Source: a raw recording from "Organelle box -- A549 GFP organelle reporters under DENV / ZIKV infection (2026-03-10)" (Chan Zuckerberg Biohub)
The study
Live A549 human lung adenocarcinoma cells, each well carrying one GFP-tagged marker (NPM1, H2BC21, ACTB, SLC3A2 or G3BP1), were imaged in 3D every 6 h on a spinning-disk confocal under dengue infection, Zika infection or no infection (two control wells). The collection allows organelle and cell appearance to be compared across these conditions.

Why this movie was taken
It is one of 16 fields of the Zika well D4 with this marker; nobody chose it for what it shows, and fields of a well may overlap. Left: GFP-tagged SLC3A2, a plasma membrane marker, as a maximum projection that may not span the full cell depth. Right: label-free phase, one plane, reconstructed from brightfield. 0.353 µm per pixel. Four frames, at 0, 6, 12 and 18 h after the first; filming began a few hours after virus was added, exact delay and dose not given. No channel reports which cells are infected. GFP is shown with gamma 0.7 and fixed contrast, and the brightest parts can saturate; bleaching, drift and focus are uncorrected. Cells can move, divide or detach unseen between frames.

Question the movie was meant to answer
Do the SLC3A2-GFP signal, cell shape and cell number change over 18 h in a Zika-exposed well, and does any change differ from that in uninfected wells?

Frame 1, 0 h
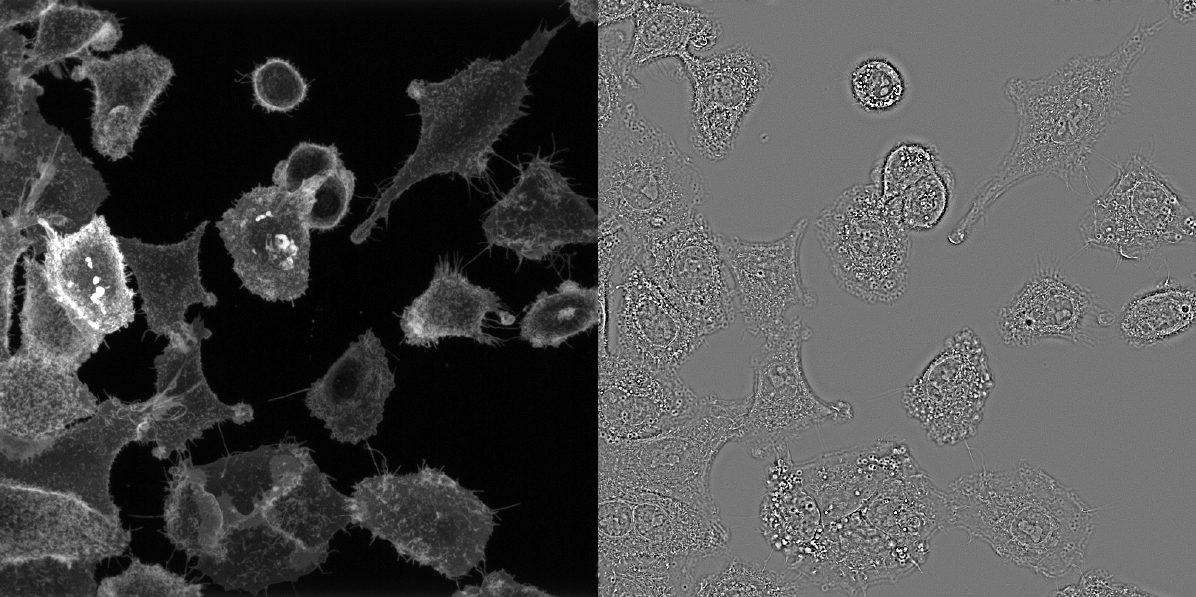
SLC3A2 (CD98 heavy chain) is a single-pass glycoprotein that carries amino acid transporters such as LAT1 to the plasma membrane and also binds β-integrins, so it links nutrient uptake to adhesion. In these A549 cells, its GFP tag traces the surface: fine microvillus-like texture, spiky margins, thin fibres reaching across bare substrate, and brighter seams where neighbours touch or overlap.

Zika virus enters by endocytosis and replicates on remodelled ER, so any effect on this marker would probably be indirect, through altered synthesis, trafficking, adhesion or cell death. The series can test that only against the uninfected wells.

A few hours after exposure, the population is subconfluent, covering about half the field, and mostly well spread, crowded on one side and sparse elsewhere, with an elongated, tailed cell that looks migratory. Surface signal differs severalfold between neighbours, probably from uneven expression and cell thickness. Two cells also hold intense clumps over the cell body, possibly endosomal, lysosomal or Golgi pools, although a projection cannot exclude surface folds; similar clumps occur in cells of an uninfected well. A rounded pair pressed together may be recent daughters. A lone round cell keeps an intact nucleus with nucleoli, so it is poorly attached or stressed rather than in mitosis. One cluster is rich in vesicles or droplets in phase, but without an infection marker, none of this can be assigned to Zika.

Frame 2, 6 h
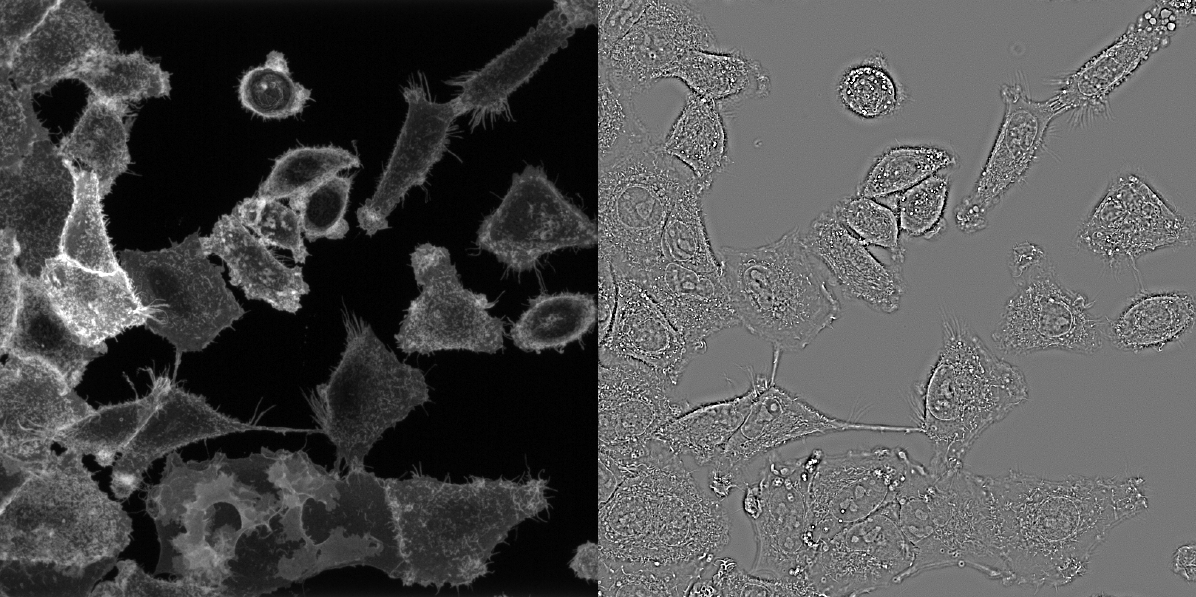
The population is still growing, spreading and migrating, with no obvious cell loss. The rounded pair has flattened into two attached cells, which supports recent daughters. Both clump-bearing cells have probably divided: each position held one nucleus and now holds two adjacent cells with similar SLC3A2 levels, as expected if daughters inherit the parent's surface protein. Their intense clumps have largely gone, leaving finer, mottled signal. Mitosis can disperse endosomes and Golgi, but recycling, degradation or unfolding of surface folds would also fit.

Two end-to-end cells now occupy the tailed cell's track. Together they cover about the same area as that cell did (roughly 1,600 µm²) at similar signal, which favours division over a neighbour moving in. Elsewhere, two thin bridges join cells across bare substrate, probably extensions or retraction remnants. The vesicle-rich cluster has spread into thin sheets, with patchy signal probably where membranes overlap or ruffle.

The lone round cell remains round, with small protrusions and new internal signal. Its intact nucleus at 0 h argues against a cell held in mitosis throughout and favours poor attachment or stress. Nothing here is specific to Zika.

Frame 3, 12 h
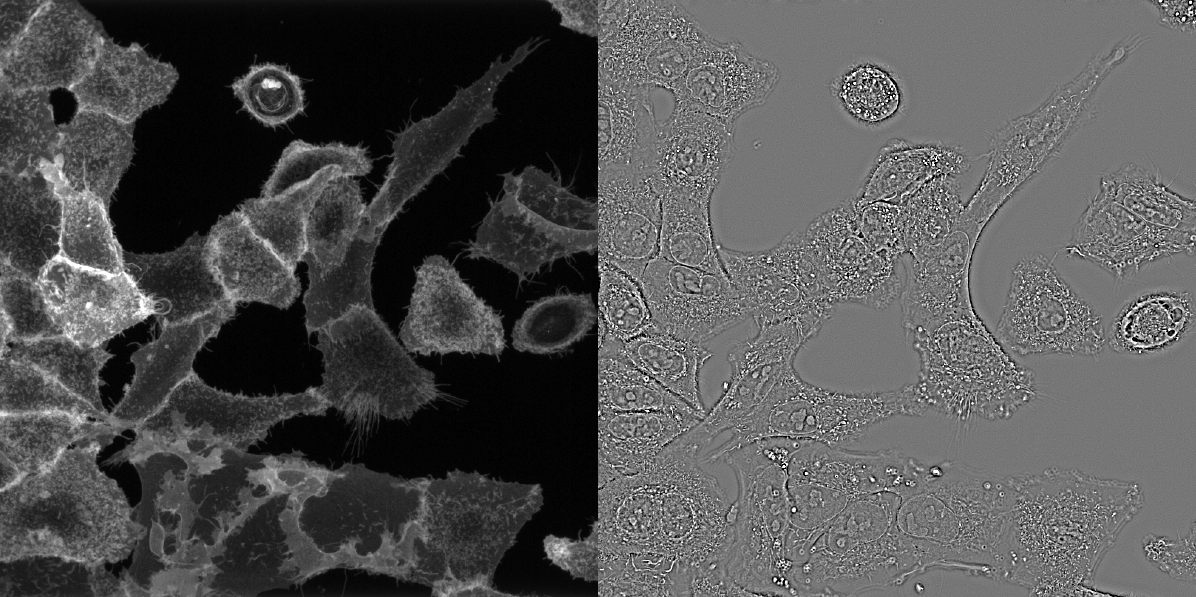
Clear compartments now ring the nucleus of the isolated oval cell, the first marked change inside a cell. Several have opened since 6 h, the largest about 3 by 5 µm, and none has a distinct SLC3A2 rim. Swollen ER, macropinosomes or stress vacuoles would fit; because no neighbour overlaps this cell in view, fluid trapped between cells is unlikely.

Meanwhile, many scattered groups have joined into a connected chain around one open gap, though several cells stay isolated. Of the two thin bridges seen at 6 h, one has given way to a broad cell contact and the other to an arm about 10 µm wide, so they were probably living extensions along which cells spread or pulled together, and a retraction remnant now seems less likely.

In the small cluster, the coarse SLC3A2 clumps have largely given way to fine surface texture, with bright straight seams between flattened cells. This fits post-mitotic respreading and membrane recycling; the seams need not mean recruitment, since two apposed membranes add their signal. A dim cell now links this cluster to its neighbour, and could be one of the end-to-end pair. The spread cell near the oval one now shows a seam and two nuclei, through division or a newcomer.

The round cell, if the same one, is still round and holds a more concentrated internal SLC3A2 pool, which fits stress. The vesicle-rich sheets remain attached. There is no widespread rounding or marker loss, which does not exclude infection.

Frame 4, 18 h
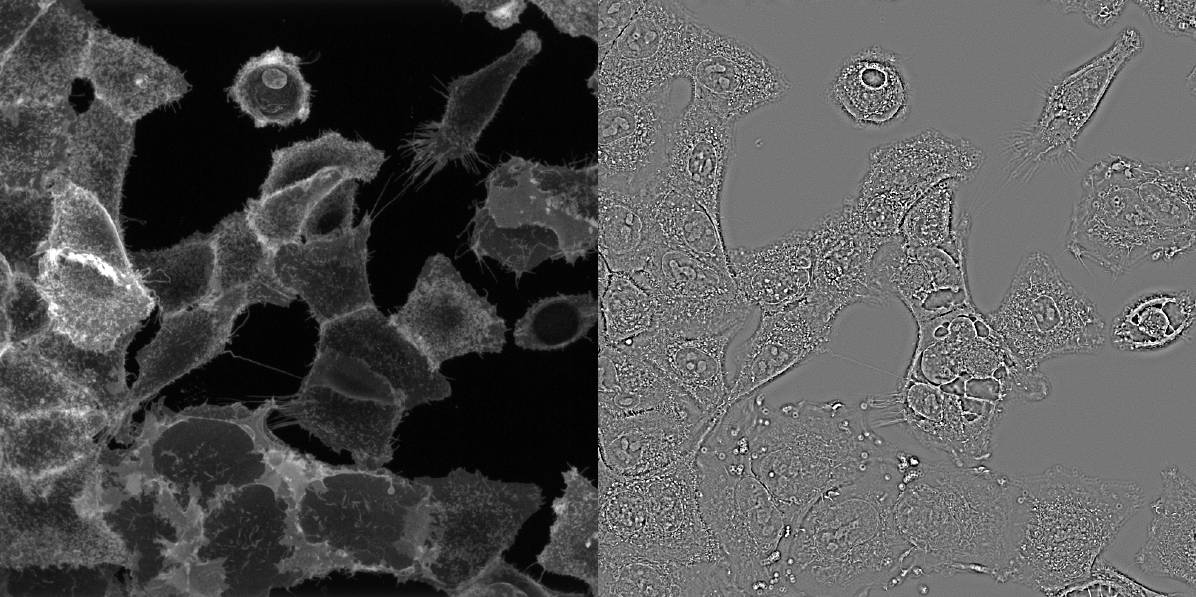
Large vacuoles now fill several cells of the chain beside the gap, while most of the population stays spread. In the isolated oval cell, the small compartments of 12 h have given way to fewer, larger ones, up to about 6 by 10 µm, as expected if they swell or fuse; in the chain, compartments up to about 12 µm long press around the nuclei. Zika infection swells the ER into vacuoles in other human cells (PMC6971992, PMC7508361), and most of these lack an obvious SLC3A2 rim, as ER would. Macropinocytosis or stress could look similar; fluid trapped between overlapping cells remains possible in the chain but fits the isolated cell poorly. Similar vacuolated cells occur at this time in two other fields of this Zika well, but comparable groups were not seen in three uninfected fields from two wells, which makes a link to Zika plausible without showing that these cells are infected.

The round cell differs: its internal pool now coincides with a single vacuole about 9 by 7 µm that carries SLC3A2, perhaps endosomal.

Contacts are being rearranged. The elongated cell has detached and shortened, leaving long retraction fibres toward its former contact. The contact below the gap has also broken, with fibres marking the separation and a thin tether crossing above. Where one spread cell stood beside the gap there are now two vacuolated ones, through division or because the cell below the gap moved across, and the upper one has gained a new neighbour. The vesicle-rich sheets have flattened further, with sparse microvillus-like protrusions between brighter, probably overlapping margins; similar bright patches appear in uninfected wells.

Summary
SLC3A2 partners amino acid transporters and integrins at the plasma membrane, so its GFP tag outlines how these A549 cells spread, adhere and touch. At 0 h, they were subconfluent and showed severalfold differences in signal; two held intense clumps. By 6 h, a rounded pair had flattened and each clump-bearing cell's place held two cells with finer signal, which suggests division although no mitosis was caught. By 12 h, migrating and spreading cells had joined into a chain around an open gap, and clear compartments had opened around the nucleus of the isolated oval cell. By 18 h, these had given way to larger ones, large vacuoles had appeared in several cells of the chain, and some contacts had broken: retraction fibres marked them, and the elongated cell had shortened. One cell remained round throughout, if it is the same cell. Most others stayed attached and spread, with SLC3A2 at their surface.

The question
Partly. SLC3A2 signal does not clearly change: its median over cell area stays within about 10% of the start here, and three uninfected fields also drift by only about 10% or less; saturation, bleaching and projection depth limit this. Cell-covered area rises from 49% to 65%, close to 49% to 67% in the best-matched uninfected field (others 52% to 82% and 55% to 80%), so spreading and growth show no clear difference. Cell number probably rises, but cells entering or leaving prevent a reliable count, and a few blebbing or shrunken cells occur in both conditions. Dispersing clumps or patchy flattened sheets are not specific to Zika, since clumps and patches both occur without virus. Shape differs in one respect: vacuolated cells were seen by eye in all three Zika fields examined by 18 h, whereas three uninfected fields showed only isolated small compartments. Vacuolation is therefore the best candidate effect, but the Zika fields share one well and no marker shows which cells are infected, so it is an association.

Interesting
1. Vacuoles start by 12 h in one cell, are widespread in the chain by 18 h, and mostly lack an SLC3A2 rim, which would fit swollen ER; Zika causes this in other human cells (PMC6971992, PMC7508361). Macropinosomes, or fluid between overlapping cells in the chain, remain possible. Vacuoles are likely, their origin uncertain. Test with an ER marker, fluid-phase dextran and viral envelope or NS3 staining, in replicate wells against uninfected ones.

2. The round cell's internal SLC3A2 appears at 6 h, concentrates by 12 h and coincides with a phase-visible vacuole about 9 µm wide at 18 h. This may be an enlarged endosome or lysosome, or another cell's remains engulfed. Coincidence is fairly clear, identity unknown. Test with z-stacks, LAMP1 or Rab markers and minute-scale imaging.

3. The vesicle-rich cells flatten into smooth sheets with sharp-edged brighter patches, and the pair at the far side looks similar at 18 h. Uninfected cells show such patches too, so infection is not needed. Overlapping lamellae adding their signal is likely; true SLC3A2 domains are less so. Test with the 3D stacks and a second, uniform membrane marker.

